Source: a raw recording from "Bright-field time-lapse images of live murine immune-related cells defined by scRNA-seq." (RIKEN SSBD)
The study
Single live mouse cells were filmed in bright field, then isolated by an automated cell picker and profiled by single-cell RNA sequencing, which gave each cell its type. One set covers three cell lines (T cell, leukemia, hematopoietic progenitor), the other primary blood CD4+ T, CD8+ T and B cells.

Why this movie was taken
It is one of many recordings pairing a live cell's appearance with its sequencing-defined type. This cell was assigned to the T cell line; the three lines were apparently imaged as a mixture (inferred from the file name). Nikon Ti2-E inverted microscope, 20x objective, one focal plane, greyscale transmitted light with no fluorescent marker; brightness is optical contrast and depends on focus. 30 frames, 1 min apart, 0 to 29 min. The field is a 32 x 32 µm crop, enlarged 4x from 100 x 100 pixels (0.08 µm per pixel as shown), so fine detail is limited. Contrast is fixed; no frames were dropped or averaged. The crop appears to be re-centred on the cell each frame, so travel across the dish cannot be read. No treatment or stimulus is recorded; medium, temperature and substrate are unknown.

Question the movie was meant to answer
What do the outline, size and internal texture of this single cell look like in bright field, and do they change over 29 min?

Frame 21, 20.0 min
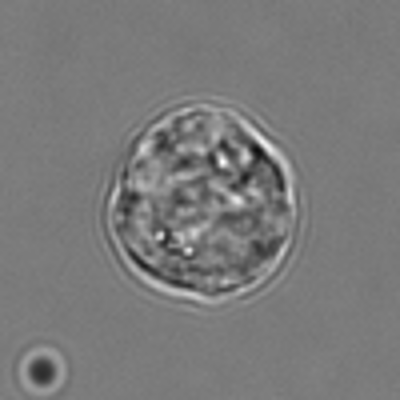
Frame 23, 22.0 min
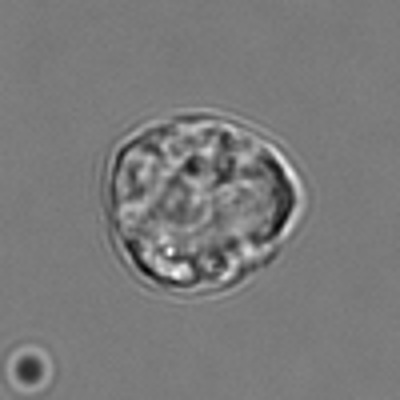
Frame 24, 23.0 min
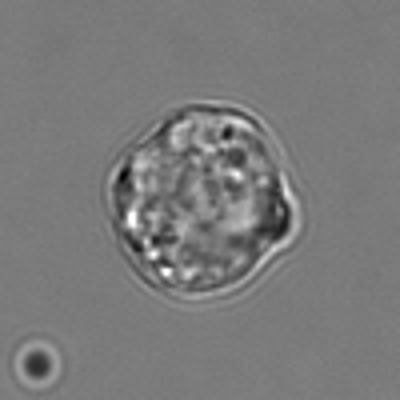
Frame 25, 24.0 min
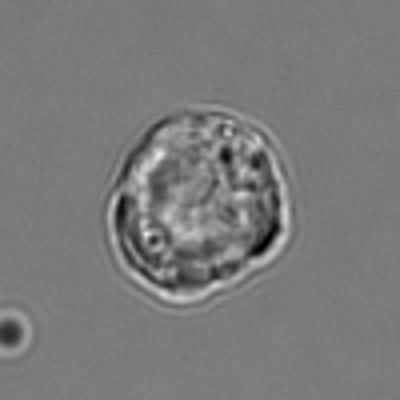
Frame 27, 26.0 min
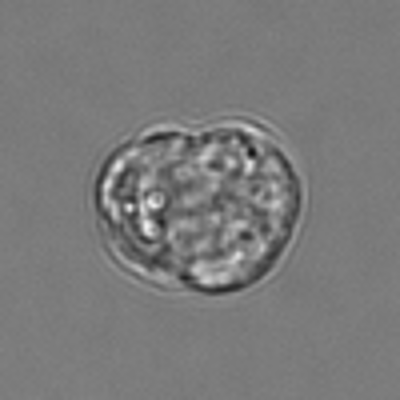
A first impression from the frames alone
A bulging, dark-edged sector appears to travel round the cell in one direction for about five minutes. The notes treat these frames as separate bulges forming and relaxing. Read in order, the thick dark band sits on one upper flank at 20-21 min, at the blunt tip at 22 min, in the knob at 23 min, and beyond it on the lower flank at 24 min, with a weaker dark arc farther on at 25 min. By eye each step is in the same direction and is roughly 15-20 degrees between 21 and 24 min. The compact bodies on the far side do not show an equally steady turn. Circulating blebs or lobes (circus movements) are known in other rounded cells. A travelling zone of weak or newly rebuilt cortex is inferred here. A slow rotation of one fixed bulge, or changing tilt, remains a strong alternative at one frame per minute.

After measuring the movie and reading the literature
A dark edge band creeps around one cell
Once, in one rounded mouse T-line cell, a dark band just inside the edge shifted one way along the right side over five once-a-minute pictures while the bulge beside it stayed roughly in place; whether anything in the cell's skin really moved is untested.

What the claim needs and lacks: a focus stack, frames every few seconds, and labelled membrane and actin. None exists for this file, so cause and mechanism are untested.

What is seen is one event in one T-line cell. Over frames 21-25 the most prominent dark band inside the edge moves 318, 336, 6, 15, 27 degrees clockwise, 4 of 4 steps one way, about 17 degrees or 2.5 um per minute. Both ends advance. A search of all 30 frames picks this as the best moving line (shuffle p about 0.001). Because two of five depth windows had missed it, I added four measures independent of that choice; all find it, p = 0.002-0.005, including with the crop centre as origin.

Against it: frame 26 does not continue the line, so my earlier fifth step is withdrawn. The search is also not fully specific: 3 of 4 other movies gave p below 0.05 for some measures, some matching slow drift of the outline and some not. None shows a comparable isolated band, so the count is 0 of 5 opened, one judged by eye only.

The travelling bulge in the original title is not confirmed. The lobe lies at 27, 354 and about 15 degrees in frames 22-24 and is gone by 25. Its upper notch advances while the lower stays near 51-66, suggesting it narrows from one side.

Rotation of the whole cell fits poorly but is not firmly excluded. Compact bodies show no steady turn. The best interior shifts are -3, -15, +36 and +33 degrees: the first two oppose the band, the last two agree, and all correlations are low. Rolling out of plane remains possible. Rim contrast in bright field depends on focus and edge slope, so a single focal plane could produce the shift; re-centring and enlargement are unlikely to. Fast circulation could be aliased.

The best account is a transient lobe drawn in unevenly while nearby margin passes through focus (about 50%); roll or tilt about 25%; a travelling cortical zone about 15%.

The record reports none of this and no associated paper was found. The nearest opened paper describes edge waves in non-adherent Dictyostelium, about 14 times faster and carried by shape; contraction waves in mouse blastomeres and blebbing in drug-treated T cells are also known. What is left as new is one slow, partial, unlabelled shift of rim contrast, of low interest until repeated.

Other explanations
1. Travelling cortical zone or circus movement: about 15%. For: 4 of 4 steps one way. Against: only about 70 deg of arc, ends by frame 26, no travelling bulge, no repeat; no marker.

2. Tilt or roll through the single focal plane: about 25%. For: rim contrast depends on focus; interior correlation only about 0.1-0.3 between these frames. Against simple tilt precession: polarity axis 46, 28, 352, 36, 54, 33 deg in frames 21-26 does not march throughout, though it does advance from frame 23 to 25. Out-of-plane rolling not excluded.

3. Rigid in-plane rotation with a fixed bulge: about 5%. Best interior shifts -3, -15, +36, +33 deg for the four steps, net about +51 against the band's +69; so the last two steps are in the band's direction, which counts partly for rotation, but the first two are opposite and all correlations are low. Compact bright bodies stay lower left without a steady turn; a dark body in frames 24-26 is at 288, 298, 296 deg. The method gives 0.68-0.97 in plate14_93, so it works where texture persists.

4. Chance joining of unrelated arcs: about 5%. p = 0.002-0.005 with depth-independent measures, but the event was nominated before testing in one movie, and the search also gives low p in other movies.

5. Aliasing at 1 frame/min: a fast circulating feature could look slow; untestable here, a form of rival 1.

6. Mirror sweep on the opposite flank (195, 177, 150 deg, frames 24-26): p = 0.016 post hoc, 0.18 over frames 21-26. Not supported.

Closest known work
NEAREST, opened: PMC3305346, curvature peaks travel along the edge of non-adherent Dictyostelium at about 35 um/min, absent in myosin II-null cells. Same: a feature moving along the margin of a non-adherent cell. Differs: about 14 times faster, carried by shape, amoeba. Left as new: only one slow, partial, label-free rim-contrast shift in a T-line cell, without a travelling bulge.

PMC8982894 (opened): periodic contraction waves travel around mouse blastomeres, periods about 80-150 s. Differs: periodic, embryo cells.

PMC12148041 (opened): actomyosin waves deform swimming Drosophila fat body cells. Differs: labelled actin, other cell type.

PMC2808253 (opened): nocodazole-treated CCRF-CEM T cells extend sequential blebs in one region. Nearest cell type. Differs: drug; passages read describe no travelling rim band. Its references to Bornens 1989 and Paluch 2005 are unread leads.

PMC7028084 (opened, term search only): T cell blebbing after partial Arp2/3 loss; no circus or rotation passage. PMC9337749 and PMC4632591 (opened, term searches): no circus passage. PMC5762918 (not opened; listing only): fast cortical waves in immune cells. PMC7499394, lymphocyte swimming: not available.

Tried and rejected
Sampling near the mask edge (8-30 px) showed the band only faintly. Travelling bulge in the radius kymograph: none in this window. Tilt precession: no consistent march. Mirror sweep: not significant over the full window. Band search in four other movies: no comparable event, some low p values. Frame 26 as a fifth step: dropped, it depends on a hand-placed window.

DATA PROCESSING: no averaging or projection; the record states a fixed linear contrast, 4x bicubic enlargement and no dropped frames, and no consecutive frames are identical. Re-centring shifts but does not rotate the image; using the crop centre instead of the cell centroid leaves the line. The 4x enlargement limits fine detail. The single focal plane and 1 min interval could produce or distort it (rivals 2 and 5). Frames 21-25 are an excerpt, but the search covered all 30.

